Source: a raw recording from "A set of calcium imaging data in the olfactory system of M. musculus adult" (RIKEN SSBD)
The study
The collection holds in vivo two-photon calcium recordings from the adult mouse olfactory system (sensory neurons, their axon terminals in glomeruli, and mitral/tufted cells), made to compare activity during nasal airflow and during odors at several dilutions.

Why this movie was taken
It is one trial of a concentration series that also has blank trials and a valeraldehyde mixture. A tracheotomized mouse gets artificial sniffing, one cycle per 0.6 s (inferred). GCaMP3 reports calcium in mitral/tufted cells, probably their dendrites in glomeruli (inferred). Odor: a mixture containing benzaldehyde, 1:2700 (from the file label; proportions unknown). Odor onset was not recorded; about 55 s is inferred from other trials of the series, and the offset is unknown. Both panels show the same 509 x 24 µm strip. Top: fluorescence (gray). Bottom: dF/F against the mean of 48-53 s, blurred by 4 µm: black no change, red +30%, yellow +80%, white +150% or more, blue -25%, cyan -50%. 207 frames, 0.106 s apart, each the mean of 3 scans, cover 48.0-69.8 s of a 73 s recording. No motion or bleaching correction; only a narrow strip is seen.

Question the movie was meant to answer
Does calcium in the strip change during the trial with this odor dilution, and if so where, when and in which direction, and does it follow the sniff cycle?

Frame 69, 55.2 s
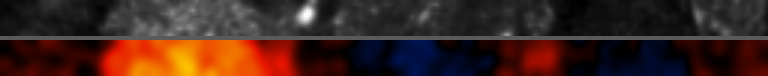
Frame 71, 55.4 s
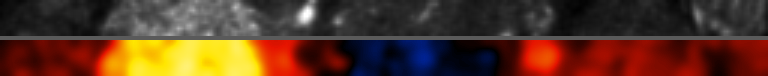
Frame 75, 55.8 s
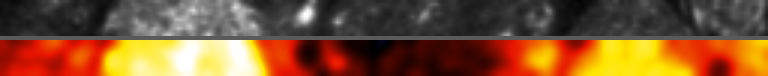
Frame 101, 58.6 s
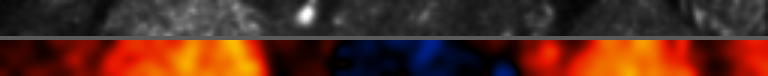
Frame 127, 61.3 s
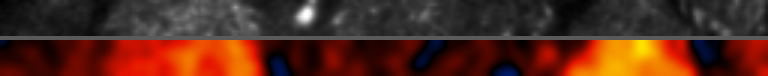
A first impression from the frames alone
The late activity map repeats the map of the very first odor burst, not that of the plateau. Seen: at 55.2 s the active set is the broad glomerulus (about 50%), its flank (about 24%) and the far edge of the central territory (about 16%), with the weakly labelled glomerulus still near rest. From 63.6 s nearly the same set recurs (about 42%, 22% and a moderate far-edge rise), and the weakly labelled glomerulus is again near rest. The 55.8-61 s map adds the weakly labelled, mottled and outermost territories, which also rise in the blank. Inference: the first and last maps may show the most sensitive inputs at low odor concentration, with a delivery-linked drive superimposed between them. This pattern match supports residual odor over a rebound private to one glomerulus.

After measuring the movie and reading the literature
After odor, the first-burst activity pattern returns
In one mouse's smell center, in three of three trials with one odor mixture, the activity pattern seen about 2 to 8 seconds after delivery apparently ends closely matches that of the very first odor sniff; lingering odor is the likely cause, but odor was not measured.

What could not be tested comes first: odor and airflow were not measured, so the cause is inferred, from one mouse and one trial per dose.

When odor reaches this mouse, the first sniff does not light the strip evenly. At 55.2 s a broad glomerulus, its flank and the far edge of the central territory rise while a weakly labelled glomerulus is at rest. One sniff later that glomerulus is strongly active too, until about 61.5 s. The strip then returns to the first pattern.

The match is seen, not inferred. Late and first-sniff maps correlate 0.98, late and plateau 0.57; without the broad glomerulus and flank, 0.81 against 0.19. The grey panel agrees, and some match survives removing the far edge and weak glomerulus as well. Drift of about 0.4 um is too small to make it. Still, the far edge follows the broad glomerulus in all five movies, so few units are independent.

It holds in 3 of 3 benzaldehyde-mixture trials. At 1:900 the margin outside the broad glomerulus is small (0.76 against 0.51). It is absent in the one blank, and in the one valeraldehyde trial the late map is the plateau map, because the weak glomerulus stays active.

Lingering odor is likeliest. The late wave grows with dose, the weak glomerulus lets go later at higher dose, and each sniff drives the late wave more than at baseline. Suppression then recovery at 1:900 suits a sensitive glomerulus that rises then falls with concentration, a known type.

Several results resist this. At 1:8100 the broad glomerulus falls to zero at 61.8 s, then climbs for seconds, and its late wave is no shorter. A delayed release of odor, or a rebound in the bulb, would do that. The lowest dose's blank-subtracted plateau matches the first map only moderately, and the late map poorly outside the broad glomerulus (0.19). Sniff timing does not decide, since its reference moves. The nearest published post-odor maps are inverted relative to the odor map; this one is not.

The idea of a delivery-linked drive between the two maps is half right. The blank shows such a plateau, but the weak glomerulus exceeds it in dose order (0.14, 0.40, 0.68). The first frame is also partly a latency map, since that glomerulus rises within the same sniff.

The source paper was not found. The pattern stands for this mixture in this mouse; wider claims do not.

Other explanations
1. Post-odor rebound, or raised gain of the airflow response, in channels driven first: about 25-30%. For: dip and slow rise at 1:8100; recovery after suppression at 1:900. Against: late broad rise is small in valeraldehyde (0.22) where plateau suppression was deepest; does not itself explain the weak glomerulus's prolonged sniff-gated tail at 1:900. Untested: needs receptor-terminal imaging.
2. Delayed puff at a valve or flow switch near 61.5 s: a form of lingering odor, would explain the dip, included in the 50-55%; not separable here.
3. The first map is a latency map rather than a sensitivity map. Partly shown: the weak glomerulus rises within the same sniff (0.19 by frame 72) and with the broad one in valeraldehyde. Compatible with the match, weakens its meaning.
4. Match carried by one channel. Partly: the far edge tracks the broad glomerulus; but r stays above the plateau's after removing broad, flank, far edge and weak (0.65-0.70 vs 0.31; at 1:900 0.37-0.52 vs 0.10; at 1:8100 0.75-0.84 vs 0.67).
5. Slow calcium decay: against, the signal dips then rises and is more sniff-modulated.
6. Motion: excluded as main cause. Scatter or the 4 um blur could feed the flank next to the broad glomerulus, hardly the far edge about 180 um away.
7. Processing: averaging three scans, the 4 um blur and averaging across the strip cannot create a late rise absent in the blank. The unsubtracted detector offset shrinks dF/F in dim territories but equally in all maps. The narrow strip hides other glomeruli, and the excerpt's end at 69.8 s may hide a later return in valeraldehyde.

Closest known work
Nearest opened: PMC13066794 (passages): mitral/tufted glomerular imaging in mice, persistent OFF activity anticorrelated with ON activity, odor offset checked by PID. Same compartment and seconds-long post-odor activity; differs in sign: here the late map matches the first-sniff map. It lists mixtures and concentration as untested.
PMC11908152 (passages): nearly half of mitral/tufted glomeruli rise then fall with concentration, more so in sensitive ones. Same as the broad glomerulus's behaviour; no post-offset map in the passages read.
PMC6397952 (passages): some M/T cells code concentration decrements between sniffs, a possible OFF mechanism; no such map match in the passages read.
PMC3610170 (passages): apparent offset responses from sniff bursts; here the cycle is steady at 0.6 s.
PMC4672005, PMC8127944, PMC5517565 (passages): nothing matching.
PMC9352350 and PMC5684307 (abstracts only): sensitive inputs at low concentration; earliest receptors as a code.
Left as new: only that the late map equals the first-sniff map in 3 of 3 trials of one mixture in one mouse.

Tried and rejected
Motion artefact: rejected. Plateau = first map + blank: poor fit. Low-dose map test: moderate to poor. Frame-wise match to main frame 69 without broad+flank: only 0.32 at 1:900, -0.29 in valeraldehyde. Late cycles lose the match as the wave fades: 0.08 in the last at 1:8100, 0.38 at 1:900. Sniff phase as evidence for weak odor: withdrawn, unstable reference. Broad glomerulus as sole driver: not supported, but independence is limited. Ten searches found no report of this match.

